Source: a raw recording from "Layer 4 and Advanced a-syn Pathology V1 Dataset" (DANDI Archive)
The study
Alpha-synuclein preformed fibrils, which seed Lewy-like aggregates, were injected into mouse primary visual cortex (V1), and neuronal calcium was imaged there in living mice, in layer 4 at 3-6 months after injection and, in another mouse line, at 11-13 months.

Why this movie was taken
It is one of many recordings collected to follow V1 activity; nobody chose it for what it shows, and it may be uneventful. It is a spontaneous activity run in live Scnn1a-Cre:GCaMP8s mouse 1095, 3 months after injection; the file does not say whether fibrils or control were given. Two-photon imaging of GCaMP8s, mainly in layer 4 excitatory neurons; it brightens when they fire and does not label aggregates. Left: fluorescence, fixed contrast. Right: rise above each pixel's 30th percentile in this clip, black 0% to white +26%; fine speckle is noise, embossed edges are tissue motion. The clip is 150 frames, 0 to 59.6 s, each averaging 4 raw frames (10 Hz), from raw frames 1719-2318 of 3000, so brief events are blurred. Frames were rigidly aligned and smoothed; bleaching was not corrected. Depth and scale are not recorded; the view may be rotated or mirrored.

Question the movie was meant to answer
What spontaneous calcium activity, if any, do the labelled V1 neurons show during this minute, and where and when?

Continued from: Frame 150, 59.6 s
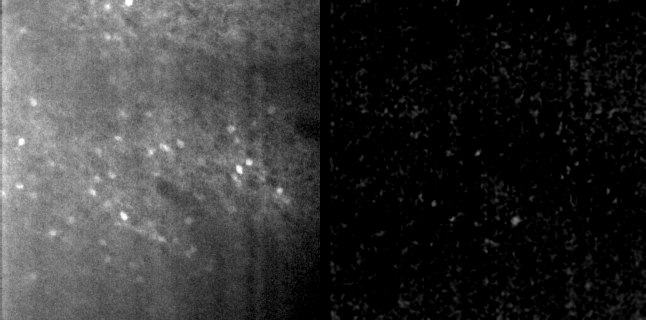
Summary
Layer 4 excitatory neurons in V1 normally relay thalamic input and excite one another, while inhibition keeps firing sparse. Spikes let calcium in, and GCaMP8s reports it. Here most labelled cells stayed near baseline while activity moved among scattered neurons, and a few of them returned repeatedly. The most persistent was a far neuron near the upper tissue edge, active at 0 to 5 s, in bouts from 15.2 s, continuously from 19.2 to about 24 s, and again near 38.8 and 49.6 to 52.8 s. A neuron near the vascular shadow fired repeatedly from 8.4 to 11.6 s and again at 29.2 s, and another across the shadow fired at 18.0, 21.2, 25.6 to 27.6 and 38.0 to 39.2 s. A recruited soma peaked at 22.8 s and took several seconds to fade. Brief co-activations of three to seven cells came at 28.4, 33.6, 39.2, 43.2 and 47.6 s. Two neighbouring cluster cells brightened at 45.2 s, when the row-end neuron was also active. Three upper-edge cells peaked near 53.4 s, then a neuron between shadow and cluster gave the largest transient, peaking at 54.0 s and lasting about 5 s, until the network was nearly quiet at 59.6 s. The background swung by several percent across the whole field; neuropil activity, movement and imaging brightness could all contribute.

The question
The movie answers this partly. Labelled neurons did show spontaneous activity: sparse, staggered somatic transients spread across the field, with no convincing population-wide event. The number of cells active together never clearly exceeded what independent firing with the same rates would give. The clearest signals are compact somata that also brighten in raw fluorescence: the recruited soma at 22.8 s (about 64% above baseline), the neuron between shadow and cluster at 54.0 s (about 74%), the shadow neuron at 9.6 and 10.8 s, the far somata at 22.0 and 30.8 s, and the cluster neighbour and row-end cell at 45.2 s. Crescents, rings and dark-flanked spots, often on the brightest cluster neuron, remain uncertain because tissue moved. Spike counts, weak events and true neuropil activity cannot be resolved, and with treatment unknown, nothing here shows an alpha-synuclein effect.

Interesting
First, some neurons stayed active for several seconds. The two largest transients halved in about 1.3 to 1.4 s, far slower than GCaMP8s in V1 layer 2/3 cells (median about 0.14 s, PMC10060165), and the far neuron, the row-end cell and the neuron between shadow and cluster rebounded during their runs. This could mean waning repeated firing, high excitability or slow calcium clearance. I am fairly confident of the duration, but not the cause. Faster imaging with targeted electrical recording would separate these, and treated and control mice could then be compared.

Second, neighbours sometimes brightened together, as in the cluster pair at 45.2 s and the upper-edge trio near 53.4 s, but the pair soon separated. Shared input is possible; confidence is low, because co-activation over this minute does not clearly exceed chance. Motion-corrected correlations over whole sessions and single-cell photostimulation could test it.

Third, the background repeatedly rose and fell everywhere, cell-poor areas included. The swings do not follow sideways tissue shifts, the fine tissue texture hardly changes between bright and dim moments, and similar swings occur in another mouse. Neuropil activity in V1 is coherent over at least 200 µm (PMC5519560), so shared input, perhaps linked to arousal, is a real candidate; axial movement and laser or detector changes are not excluded. Tracking running and pupil size while imaging a calcium-insensitive structural marker would test it.

